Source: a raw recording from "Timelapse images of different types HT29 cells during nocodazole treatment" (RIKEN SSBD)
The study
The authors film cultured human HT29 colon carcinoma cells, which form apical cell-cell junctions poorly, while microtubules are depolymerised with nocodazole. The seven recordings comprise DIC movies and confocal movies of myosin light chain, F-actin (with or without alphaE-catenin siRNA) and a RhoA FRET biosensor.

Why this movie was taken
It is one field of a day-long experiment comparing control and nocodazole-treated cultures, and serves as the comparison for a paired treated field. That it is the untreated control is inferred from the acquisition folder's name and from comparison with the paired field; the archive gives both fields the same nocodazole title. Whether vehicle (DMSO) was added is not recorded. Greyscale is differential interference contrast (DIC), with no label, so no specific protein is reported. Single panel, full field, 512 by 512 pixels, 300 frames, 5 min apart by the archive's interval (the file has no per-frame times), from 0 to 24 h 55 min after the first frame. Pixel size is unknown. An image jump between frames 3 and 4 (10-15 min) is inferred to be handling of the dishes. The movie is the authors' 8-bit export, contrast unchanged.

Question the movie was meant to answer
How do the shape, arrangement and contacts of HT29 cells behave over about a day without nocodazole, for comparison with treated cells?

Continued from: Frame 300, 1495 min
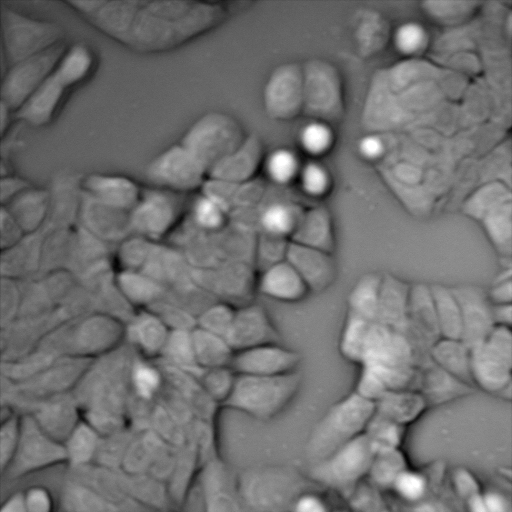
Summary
HT29 cells grow as adherent islands in which cell-cell adhesion, probably cadherin-based, is balanced against actomyosin contraction; DIC shows neither directly. Bulging cells with deep grooves at 0 min fit the weak apical junctions known in this line. Mitosis repeatedly disturbed them, with several divisions by 55-135 min and more through the day, implying working spindles. Most clear divisions followed rounding by about 35-75 min, though one oval cell took nearly three hours (525-700 min). Several cells turned ragged and then showed a smaller outline, so some daughters probably lay stacked and hidden. Daughters often re-adhered within about an hour, though not always.

Local contraction and loosening alternated. The left island came apart by 225 min and re-knit by 290 min. Cells bridging the left and central islands drew into a dome at 465-480 min, the central island split at 545-570 min, and its right side scattered by 705 min, then re-joined as a wedge-shaped arc by 890 min. The upper-right mound compacted by 1225 min and flattened by 1370 min. Division and spreading joined the left and central islands into a broad, crowded sheet by 1095 min, but gaps and rounded cells remained at 1495 min.

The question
Without nocodazole, HT29 cells keep dividing, rounding, spreading and exchanging contacts. Islands enlarge and merge, yet compaction stays local and reversible, and no lasting, smooth, uniform sheet forms. The movie answers the descriptive question clearly for this field: compare 0, 350, 705, 1095 and 1495 min, with tearing at 545-570 min and repair at 1120-1200 min. As the study's control it answers only partly. Its untreated status is inferred, possible DMSO is unrecorded, and one field gives no measure of variation. DIC cannot show junction proteins, myosin or microtubules. Because compaction occurs here too, a nocodazole effect has to appear as greater extent, speed or persistence. In the paired field, islands become smooth, flat-looking sheets by about 45 min and round cells then accumulate to the end; neither happens here.

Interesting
1. *Persistent rounding.* The left island's ball traces back to a cell that rounded by 390 min and was cleft from about 420 min; its halves never visibly parted, and it remains bright at 1495 min. Three balls above the central arc stay round from about 720 min to the end. Stalled mitosis, daughters stranded above the sheet, extrusion or death could explain them. Persistence is fairly certain, the cause is not. Histone-GFP with a caspase reporter and confocal height imaging would separate these.

2. *Rounding that seems to spread.* Neighbours round or detach in succession beneath the upper-right mound (740-850 min) and in the right island (790-830 min). Pulling by one cell may trigger contraction or loss of anchorage next door, but coincidence is possible; confidence is moderate. Spatial statistics, local RhoA activation and blocking mitotic entry would test this.

3. *A long-lived sister pair.* The sisters above the central island, born by about 120 min, apparently remain two cells to the end. They meet narrowly at 350 min, share one dome at 705 min and are cleft at 1495 min, so compaction can fluctuate without division. They also touch the central island's top cells from about 530 to 715 min, and rounded cells later, so neighbours may contribute. Confidence is moderate; labelled E-cadherin and myosin, with blebbistatin, would test it.

